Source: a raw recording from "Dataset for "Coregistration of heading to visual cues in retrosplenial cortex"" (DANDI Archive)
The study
The authors image calcium activity in posterior dysgranular retrosplenial cortex of awake, head-fixed mice inside a round, air-floated chamber with visual cues on its wall. They ask how this cortex aligns the sense of heading with visual landmarks.

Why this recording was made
It is one of many, from a set in which two sets of wall cues were swapped between recordings; this one uses the second set. A motor turns wall and floor around male mouse SKKS088. Excitatory neurons express GCaMP6s (Slc17a7-Cre transgenic), brighter when calcium rises with firing. One two-photon fluorescence panel, 1.63 µm per pixel, about 780 µm across. The clip, from the first rotation block, runs 0 to 59.6 s in 150 frames, 0.4 s apart, each averaging 4 raw frames, so faster changes are blurred. Heading advances about 31 degrees per 1.5 s, with brief slowing near 9-10.5 s and 45-48 s; full turns end at 19.1, 36.6 and 55.4 s. Cue positions were not recorded. Sideways motion was corrected, but focus shifts remain; bleaching was not corrected. Contrast is fixed, and the view may be rotated or mirrored. The clip was not chosen for its content and may be uneventful.

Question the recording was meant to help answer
Is the activity of individual neurons related to heading relative to the chamber, and does it depend on the visual cues?

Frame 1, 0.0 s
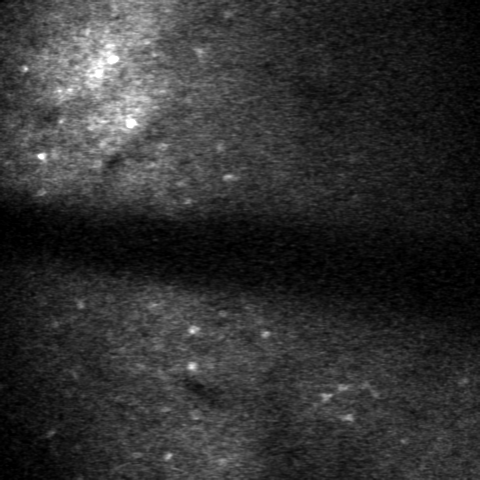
Excitatory neurons of posterior dysgranular retrosplenial cortex are being watched as the chamber turns around a head-fixed mouse. In other work, this region receives visual cortical input and head-direction signals from the anterior thalamus, and some of its cells fire only over a limited range of headings. Here the head does not turn, so vestibular canals report no rotation. Any heading signal must come from wall cues, optic flow, the moving floor or the animal's own stepping. The test is whether a given neuron's GCaMP6s rises at the same chamber angle on each of the roughly three turns. GCaMP6s decays over about a second or more, so calcium will trail firing and smear across tens of degrees.

At the start, a sparse set of compact, soma-sized bodies stands out from a diffuse haze of labelled dendrites and axons, with the brightest near one corner of the field. A broad dark band crossing the tissue is probably the shadow of a large surface vessel, and smaller dark gaps may be finer vessels. Most neurons are near background, as expected if few fire at once, but one frame cannot separate active cells from those with high resting fluorescence. The corner's stronger haze may reflect optics or expression rather than activity.

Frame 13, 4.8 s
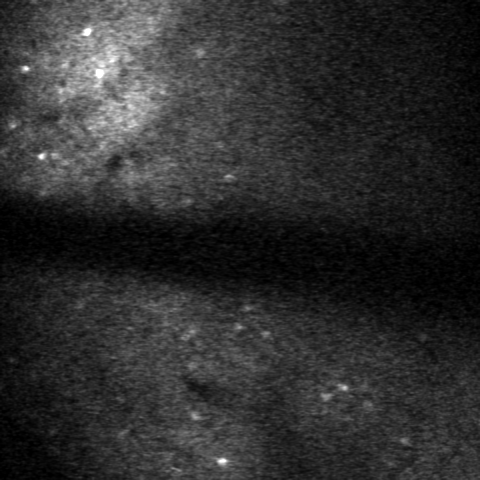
Different neurons take over as the chamber turns through roughly 100 degrees, so the active set is changing while overall activity stays sparse. The bright neuron at the lower edge of the strong haze weakens unevenly over about 2.5 s, and two neighbours beyond the vessel shadow dim over about 2 s, a pace that fits GCaMP6s decaying after firing stops. Meanwhile one cell in the hazy corner lights up by 0.8 s and stays bright, and another far below the shadow rises by 2.4 s and holds. A third, just above the shadow, is raised only from about 1.6 to 3.2 s.

Cells rise and fall in opposite directions while others, such as the soma near the left edge above the shadow, stay bright, so a uniform focus shift is an unlikely cause. Active and fading cells are intermixed, with no wave crossing the tissue. This is what heading-tuned cells with different preferred angles would probably produce, but stepping or spontaneous bursts could too; only recurrence at the same angle can decide.

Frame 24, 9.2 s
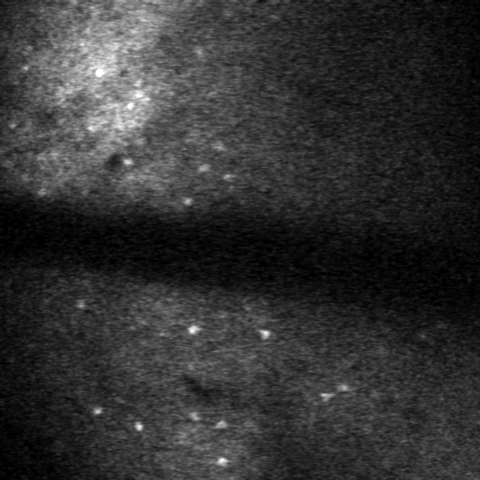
The active set turns over again as the chamber sweeps through roughly another 90 degrees. In the hazy corner, one soma dims sharply by 6.4 s. Beside the left edge, a cell fades within about a second while its immediate neighbour is raised at 5.6-6.4 s, then fades too. Adjacent neurons therefore fire at different times, which argues against a shared local drive.

Beyond the vessel shadow, two previously silent cells at the lower left appear at 7.6 s and are clear by 8.4 s; one peaks then, while the other is still bright at 9.2 s. A separate group far along the same side has been lit since the start. If heading drives the lower-left pair, they should return near 27 and 44 s. By 9.2 s several cells on both sides of the shadow brighten together, close to the rotation's slowing, so a response to the speed change or to stepping could compete with heading tuning.

The brightest corner soma and the lowest bright cell stay lit throughout, so they are either broadly active or rich in resting fluorescence.

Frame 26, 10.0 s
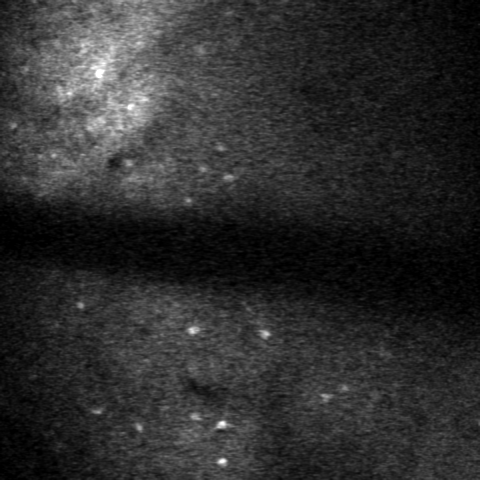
The shared brightening near the rotation's slowing proves short-lived: much of that group falls back within 0.8 s while the chamber is still slow. The cells beside the small dark gap and just above the vessel shadow dim, as do the two at the lower left and the group farther along, while one corner neuron is lost in the haze by 9.6 s. One cell goes the other way, with GCaMP6s in the neuron just above the lowest bright soma climbing steadily, probably as it fires a fresh burst.

The chamber turns only about 4 degrees between 9.0 and 10.5 s, so a joint rise and fall here fits sharp heading tuning poorly; a brief response to the speed change or stepping is possible. The lower-left pair loses about 40% of its signal in 0.8 s, in line with ordinary GCaMP6s decay over about 2 s. A near-simultaneous rise followed by such decay is what shared firing would produce, although a small focus shift cannot be excluded. The rising neuron should return near 28 and 45-47 s if heading drives it, although the second slowing then overlaps.

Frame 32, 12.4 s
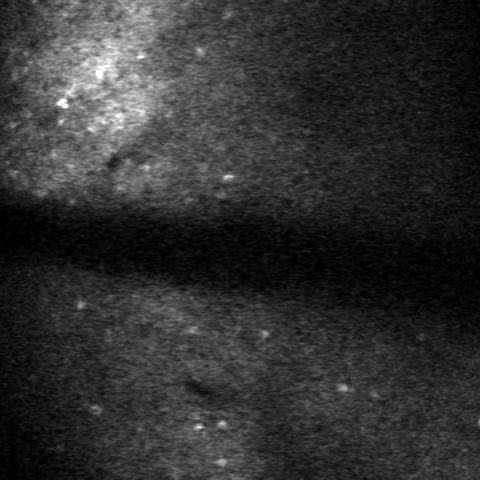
The active set changes again as the chamber speeds back up and sweeps roughly another 40 degrees, with new cells firing while earlier ones fade. In the hazy corner, one soma, or a touching pair, lights up abruptly by 12.4 s, probably a strong burst. The brightest corner soma, steady until about 12 s, dims, and so does the lowest bright cell. Active firing therefore probably supplied part of their signal, so resting fluorescence alone, which I suggested earlier, fits less well.

Below the vessel shadow, a neuron rises from 10.8 s and holds while its close neighbour, which had been climbing at 10.0 s, dims. A bright cell nearer the shadow persists until 11.2 s, then falls over about a second. In the distant group farther along, lit since the first frame, one cell fades by about 11.2 s while its neighbour dips and brightens again from 11.6 s. Both have stayed lit through about 200 degrees of turning, which fits poorly with one narrow preferred heading. These opposing changes cannot come from uniform defocus alone. If heading drives the new corner response, it should recur near 30 and 49 s.

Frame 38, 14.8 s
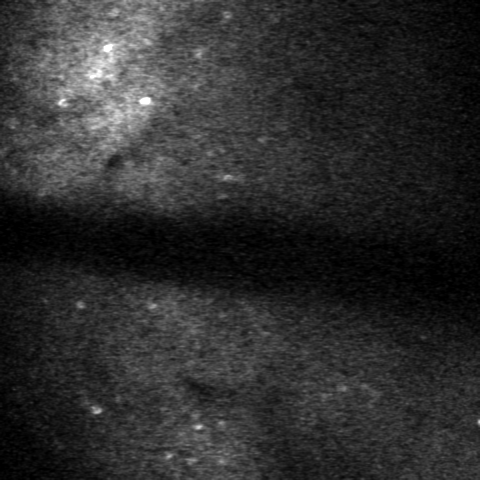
Another set of neurons takes over as the chamber sweeps roughly 50 degrees. In the hazy corner, one soma goes from barely visible at 12.4 s to among the brightest in the field at 13.2 s and stays there, probably because it fires a strong, sustained burst. A second corner neuron becomes distinct from about 13.6 s. The soma that lit up near 12.4 s fades after about 14 s to an open ring, as expected when GCaMP6s is kept out of the nucleus, so I now favour one cell over a touching pair.

Beyond the vessel shadow, the long-lasting distant neuron dims after 13.6 s. At the lower edge, one neuron bursts at 13.2 s, and as it fades a second begins to climb from 14.4 s. One of the lower-left pair brightens from 14.0 s; its first onset was at 7.6 s, about 100 degrees earlier, so one narrow heading preference fits it poorly. The corner and lower-edge bursts are cleaner candidates and should recur near 31 and 49-50 s if heading drives them.

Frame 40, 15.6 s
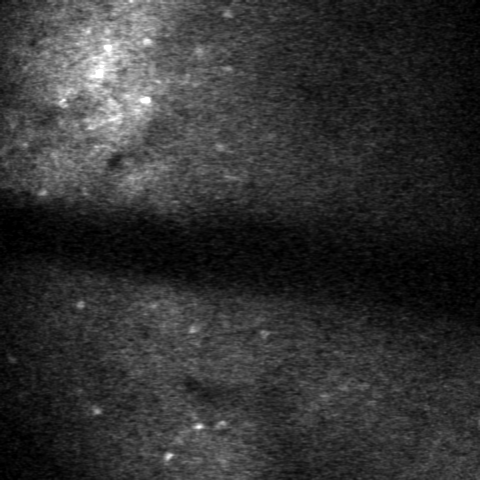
Firing shifts between many cells while the chamber sweeps only about 17 degrees. By 15.2 s one soma appears at the upper edge of the hazy corner, another beside the vessel shadow, and the neuron near the lower edge, already climbing, brightens sharply. Two cells just beyond the shadow emerge faintly and are clear by 15.6 s, as their neighbour nearer the shadow fades.

Gains only modestly outnumber losses, so a small focus shift could contribute. The vessel gaps, however, keep their outline, and the losses are mostly gradual, which leaves local firing the simpler reading. The exception is the bright cell at the field's far edge, which is lost within 0.4 s, too fast for ordinary GCaMP6s decay; residual sideways motion could carry it out of view.

The corner neuron that burst at 13.2 s stays bright, so sustained firing remains likely there. If heading drives the new responses, they should recur near 33 and 51-52 s, one cell at a time rather than only as a group.

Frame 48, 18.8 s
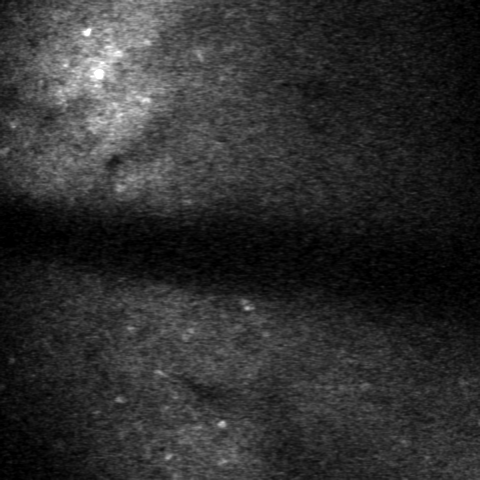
A different group of neurons comes to the fore as the chamber covers roughly 65 degrees and nears its first full turn. The clearest newcomer is a touching pair, or one elongated cell, just beyond the vessel shadow: it is absent at 17.6 s but distinct by 18.4 s, and probably a fresh burst. A neighbour deeper in that region brightens by 16.8 s and fades after 17.6 s, while the bright cell near the lower edge has lost about half its signal by 16.8 s, at an ordinary GCaMP6s pace. In the hazy corner, one soma stays bright throughout, and another peaks near 16.8-17.2 s.

The soma at the lower edge of the haze and a neuron far beyond the shadow both dim at 16.8-17.2 s, then recover by 18.4-18.8 s. Because other cells rise during that dip, interrupted firing is as likely as a shift in depth. The upper corner soma also flickers, so its brightness at 18.8 s alone is weak evidence of tuning. If heading drives the new pair, it should return near 36 and 55 s.

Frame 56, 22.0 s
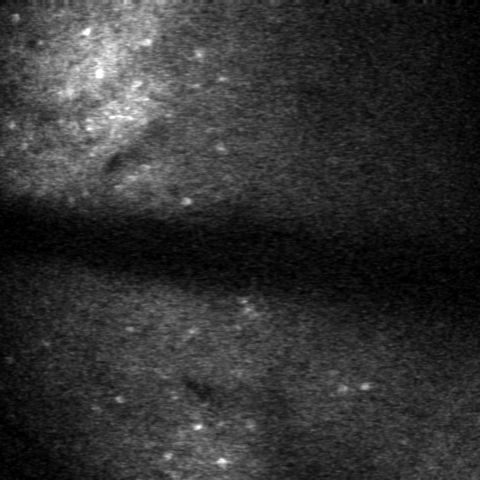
The chamber begins its second turn at about 19.1 s, so headings now repeat, and the interval ends with many neurons lighting up at once. At 22.0 s about fourteen cells, in the corner, just above the vessel shadow and beyond it, brighten within 0.4 s, almost none dim, and the diffuse haze brightens too. A change of depth should remove cells as abruptly as it adds them, and the vessel gaps keep their shape, so a joint burst of firing is more likely, though a focus shift is not excluded.

One of the risers, just above the shadow, was also raised in the first 2-3 s, at roughly the start of the previous turn, but it lit up at 9.2 s as well, so this is weak support for heading tuning.

Before that, firing passes between cells. In the distant group two neurons brighten from 20.0-20.8 s and hold; they are not the lower-left pair of 7.6 s, whose test near 27 s still stands. The lowest bright soma rises sharply by 19.2 s and persists while a neighbour fades. Two cells above the shadow, one beside the small dark gap, are raised at 20.0-20.8 s, then dim.

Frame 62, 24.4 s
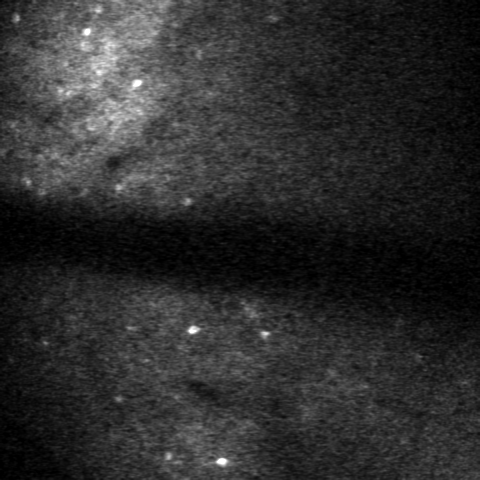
The joint burst grows and then decays as the chamber sweeps about 50 degrees. In the hazy corner, a faint soma becomes one of the brightest by 22.4 s and holds for 2 s, as a strong burst would do. Below the vessel shadow, one cell climbs over about 0.8 s, and a neighbour follows from about 23.2 s. Several smaller corner somata join at 22.4-23.2 s. These staggered, sustained rises fit firing better than a focus change. Another corner soma and the two distant-group cells dim gradually, and the neuron near the lower edge loses more than half its signal over 0.8 s, consistent with calcium decay.

The two cells below the shadow are the same ones that were bright in the first 2 s and again at 9.2 s, headings far from the present one, so they are not tuned to a single narrow angle. The cell just above the shadow is still visible at 24.4 s but fading. With the lower-left pair silent, 27 s becomes a clean test of its return. If heading drives the trio, it should recur near 40-41 s and not elsewhere.

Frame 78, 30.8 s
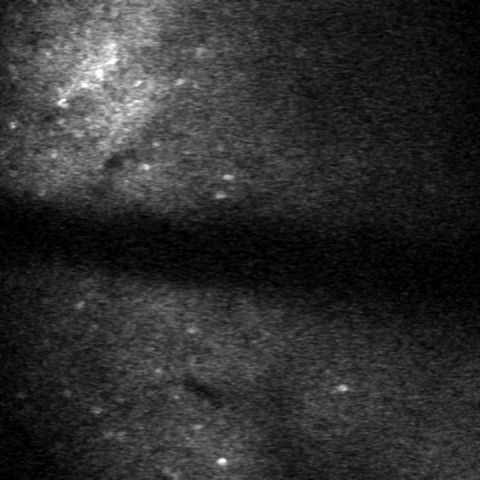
Activity passes from the earlier trio to a new, scattered set of neurons as the chamber sweeps roughly 130 degrees. In the trio, the right-hand cell below the vessel shadow fades by 26.4 s. The corner soma dips then, peaks at 27.6 s and declines, while the brighter cell below the shadow persists to 28.8 s before dimming, so its calcium stays high through about 120 degrees, which suggests broad or repeated firing.

The 27 s test fails: the lower-left pair stays dark, and so does the neuron above the lowest bright soma. One distant-group cell does brighten at 26.4-27.2 s and again from 29.6 s, but it was lit across much of the first turn. Two cells just above the shadow glimmer from 26.4 s and are clear by 29.6 s with one near the upper dark gap. They lie beside, but are not, the cells that brightened at 9.2 s, so they say nothing about the slowing.

At 30.8 s the corner soma of 12.4 s lights up again in the same place, about 20 degrees later in the turn, a fair match for heading tuning. The 13.2 s burster does not. About ten other cells and a process-like streak brighten in the same frame.

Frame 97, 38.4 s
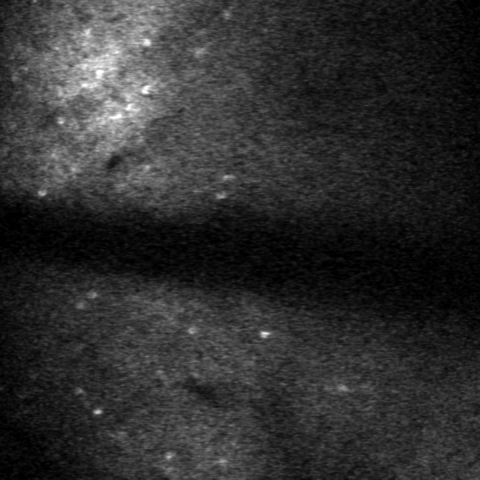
Activity moves through another set of neurons as the chamber sweeps about 155 degrees and starts its third turn, and the heading test gives a split answer. The lower-edge neuron that began to climb at 14.4 s lights up again at 31.6 s, within about 5 degrees of the same heading, and the upper-corner soma of 15.2 s returns at 31.2 s, about 30 degrees early. These two behave as heading-tuned cells should.

At 32.8-33.6 s, however, about a dozen cells brighten together, including all three members of the 22.4-24.4 s trio, now at a heading more than 180 degrees further on. That group is not locked to one angle.

Below the vessel shadow, one trio neuron stays bright until about 35.5 s, then dims while its neighbour holds bright to 38.4 s. In the corner, one soma fades as an adjacent one lights up by 36.0 s. These handoffs point to real firing. The upper-corner soma and the lower-edge cell dip together near 34.4-35.2 s, then recover, perhaps through shared input or a small focus shift. One member of the touching pair expected near 36 s brightens at 35.2 s; the other does not. The lower-left cell is bright by 35.2 s.

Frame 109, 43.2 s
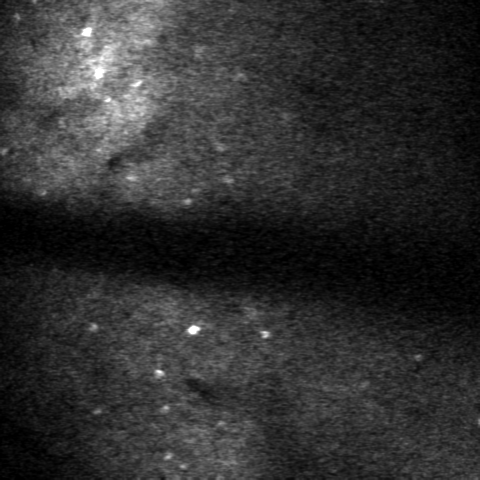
Firing moves to another set of neurons as the chamber sweeps about 100 degrees, and a joint burst again dominates its end. Two distant-group cells are clear by 39.2-40.0 s and nearly gone by 42.4 s, roughly 20-35 degrees later than the headings where the same two lit up at 20.0-22 s, so they fit a loose heading preference over two turns. They are not the lower-left pair.

The trio of 22.4-24.4 s returns together at 41.6-42.4 s: the corner soma and one cell below the vessel shadow climb from 41.6 s, and the neighbour, already active at 38.4 s, strengthens with them. That is about 40 degrees late for the 40-41 s prediction. Because the trio also lit up near 33 s, at nearly the opposite heading, its return here is weak evidence of heading tuning and better evidence that these cells fire as a set.

In the corner, the soma that had taken over at 36.0 s fades as its trio neighbour bursts, reversing the earlier handoff. Several cells above the shadow rise at the same moment while few dim, so shared firing is more likely than a depth shift, though one could contribute.

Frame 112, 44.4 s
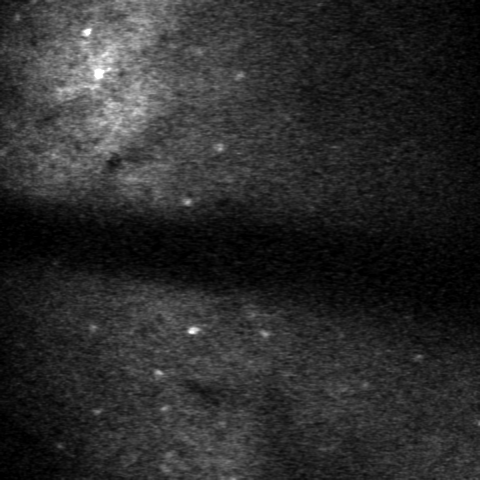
The joint burst decays as the chamber sweeps only about 25 degrees. GCaMP6s falls in many cells at once: the neuron below the vessel shadow and its neighbours, a lower-edge neuron and the cell beyond the upper dark gap all dim gradually, the lower-edge one with a time constant near 1.7 s, as calcium does once firing stops. One corner soma drops faster, losing most of its signal in about 0.8 s, and a short process-like streak shows beside the brightest corner soma, so a small focus shift may add to the decline. The vessel gaps keep their outline, which argues against a large one.

Not every cell follows. Two neurons above the shadow brighten by 43.6-44.0 s and hold, possibly from fresh firing.

The 44 s prediction for the lower-left pair fails: one member, bright since about 35 s, is already fading, and the other stays dark. Rotation has not yet slowed, so these changes cannot be a response to that slowing.

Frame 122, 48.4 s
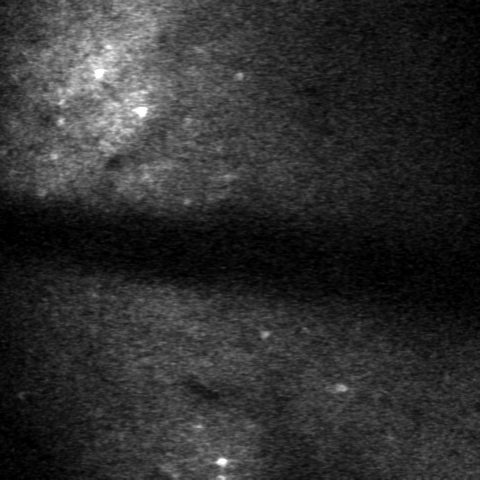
Firing passes to a new set of neurons while the chamber slows, covering roughly 55 degrees. Below the vessel shadow, the brightest neuron dims over about 3 s, consistent with firing stopping and GCaMP6s clearing; neighbours nearer the lower left fade too. In the distant group, one cell emerges by 45.2 s and strengthens. In the hazy corner, a soma at background at 46.8 s is intense by 47.2 s and stays so while the brightest corner soma holds steady, so a real burst is likely. It lies close to the 13.2 s burster and far from the 12.4 s cell, but at neither position, so it is a third neuron and tests neither prediction.

The lowest bright soma, silent since about 38 s, relights by 45.2 s, before the chamber is at its slowest, and holds. It was also on from 2.4 s and from 19.2 s, onsets at quite different headings, and it stayed on through 27-28 s, so neither one preferred angle nor slowing alone explains it. The neuron that climbed at 10.0 s does not return in this slow period, which argues against a simple response to speed in that cell.

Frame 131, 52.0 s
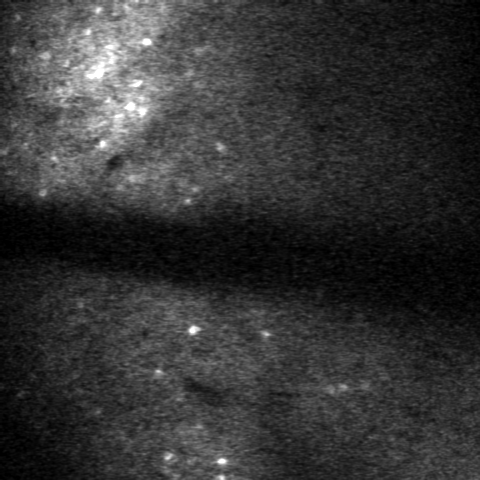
Two kinds of recurrence meet as the chamber sweeps about 75 degrees. At the lower edge, the neuron that burst at 13.2 s bursts again at 49.2 s, within about 10 degrees of the same heading, and as it fades its neighbour climbs from 51.2 s, within about 15 degrees of its onsets at 14.4 and 31.6 s. The same two-cell sequence at the same angles is the clearest sign of heading tuning so far, although the first cell was silent in the second turn. The corner cell of 12.4 s also brightens modestly from 48.4 s, close to its prediction.

At 52.0 s about fifteen cells brighten within 0.4 s, few dim, and the haze brightens. The neuron just beyond the vessel shadow leads, with somata in the upper corner and along the near side of the shadow. This matches the angle of the 33 s event, but the same set also fired near 23 and 42 s, at roughly opposite headings, so it is a recurring joint event, not a response to one heading.

Some changes are local. A soma beside the upper dark gap bursts at 49.2 s and holds about 3 s; it matches none of the first-turn bursts.

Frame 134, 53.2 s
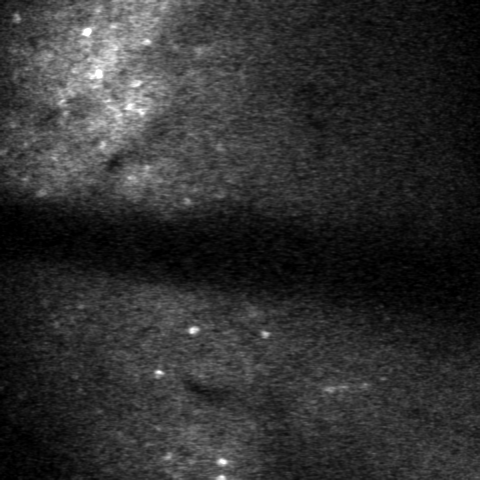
The group that came up at 52.0 s splits apart as the chamber sweeps roughly another 25 degrees, so its cells share an onset more than a common time course. The bright neuron just beyond the vessel shadow dims only slightly, its fainter neighbour peaks and starts to fade, and the lowest bright soma holds steady, all consistent with sustained or slowly decaying calcium. The other lower-edge neuron loses about half its signal. A soma in the upper corner fades by 52.8 s, and cells along the near side of the shadow weaken with it.

Two neurons keep climbing after the shared onset: an upper-corner soma that then stays among the brightest, and one beyond the shadow near the lower dark gap, which peaks at 52.8 s. The corner haze fades together with several somata in it, as neuropil activity would after a joint burst, although a small depth shift could look similar. The neuron beyond the shadow is the most reliable member of these events, but because it also fired near 23 and 42 s, at roughly opposite headings, its persistence here does not strengthen the case for one preferred angle.

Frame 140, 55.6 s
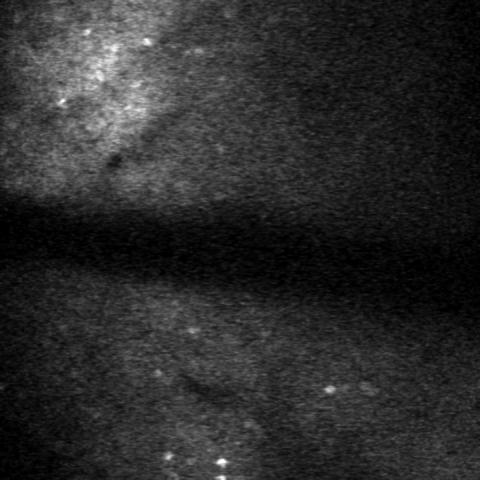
The active set turns over again as the chamber sweeps about 50 degrees and closes its third turn. Three neurons beyond the vessel shadow, including the bright one just past it and the one near the lower dark gap, dim over 1-2 s, consistent with GCaMP6s clearing after firing stops. The bright lower-edge neuron holds steady, so uniform defocus cannot explain this.

In the distant group a different neuron takes over. A cell at the near end, not distinct before about 52 s, climbs from 53.6 s and stays bright, while the far one brightens briefly, then fades, and the middle one stays faint. At least three cells therefore share that spot and fire at different times, so activity there cannot be read as one pair shifting its preferred heading. The touching pair expected near 55 s does not appear.

In the corner, two somata brighten by 54.8 s. One is the cell of 12.4 and 30.8 s, now about 100 degrees later in the turn, which weakens its match to a single heading. The background haze dims at the same time, so falling neuropil activity or a small depth shift may contribute.

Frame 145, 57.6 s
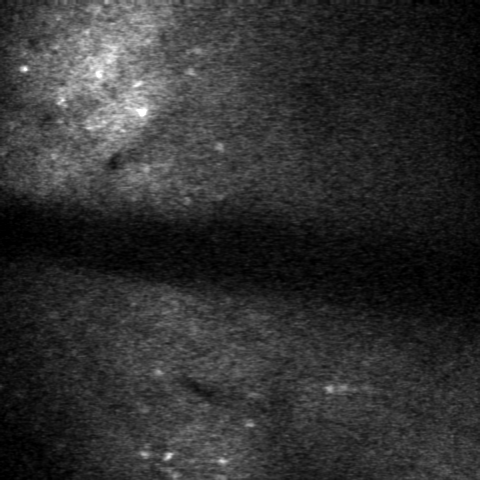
Firing passes to another set of neurons as the fourth turn begins and the chamber sweeps roughly 40 degrees. In the hazy corner, one soma becomes among the brightest by 56.0 s and stays so, while an upper-corner neuron fades over about a second. This soma is the one that burst at 47.2 s, about 170 degrees earlier in the turn, and not the corner cell of 0.8 s, so it offers no support for one preferred heading. Near the left edge, by contrast, a neuron that was bright through the first 8 s relights at 57.2 s, close to the heading where it peaked in the first turn; it stayed dark at the starts of turns two and three.

A cell above the vessel shadow is faintly visible at 57.2-57.6 s. It was raised at 1.2-3.2 s and again at 20-22 s, all near the start of a turn, but also around 42-45 s, so any tuning is loose. In the distant group, the bright newcomer weakens as a close neighbour rises; different members have been active near the start of successive turns.

At the lower edge, one neuron dims as another appears by 56.8 s. Several corner somata sharpen together at 57.6 s, from shared firing or a small depth shift.

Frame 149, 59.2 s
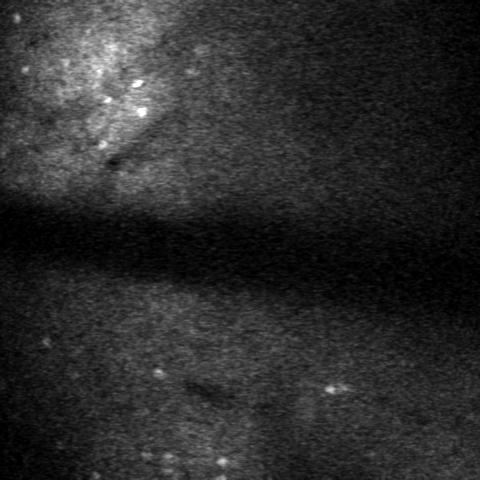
A cluster of corner neurons probably fires together as the chamber sweeps roughly 33 degrees. By 58.0 s three somata are intense: one barely visible beside the brightest corner soma at 57.6 s, and two not distinct then, including one beside the upper dark gap. They hold to 58.4 s, then the latter two fade gradually, consistent with GCaMP6s clearing after brief firing. About ten cells rise and almost none fall, which favours shared firing over a depth shift.

The first of these is the trio's corner soma. Its rise comes within about 10-20 degrees of its 22.0 s onset, but about 50 degrees before its 41.6 s onset, and it also fired near 33 and 52 s at roughly opposite headings. The cell beside the dark gap last burst at 49.2 s, almost exactly half a turn away. Firing at two opposing headings is known for some cells of rat dysgranular retrosplenial cortex in a two-compartment box whose halves were rotated copies [PMC6055052], but two events each cannot show it here.

Above the vessel shadow, the loosely recurring cell is gone by 58.4 s. Beyond the shadow, two lower-edge neurons dim while another persists, and the distant group stays active.

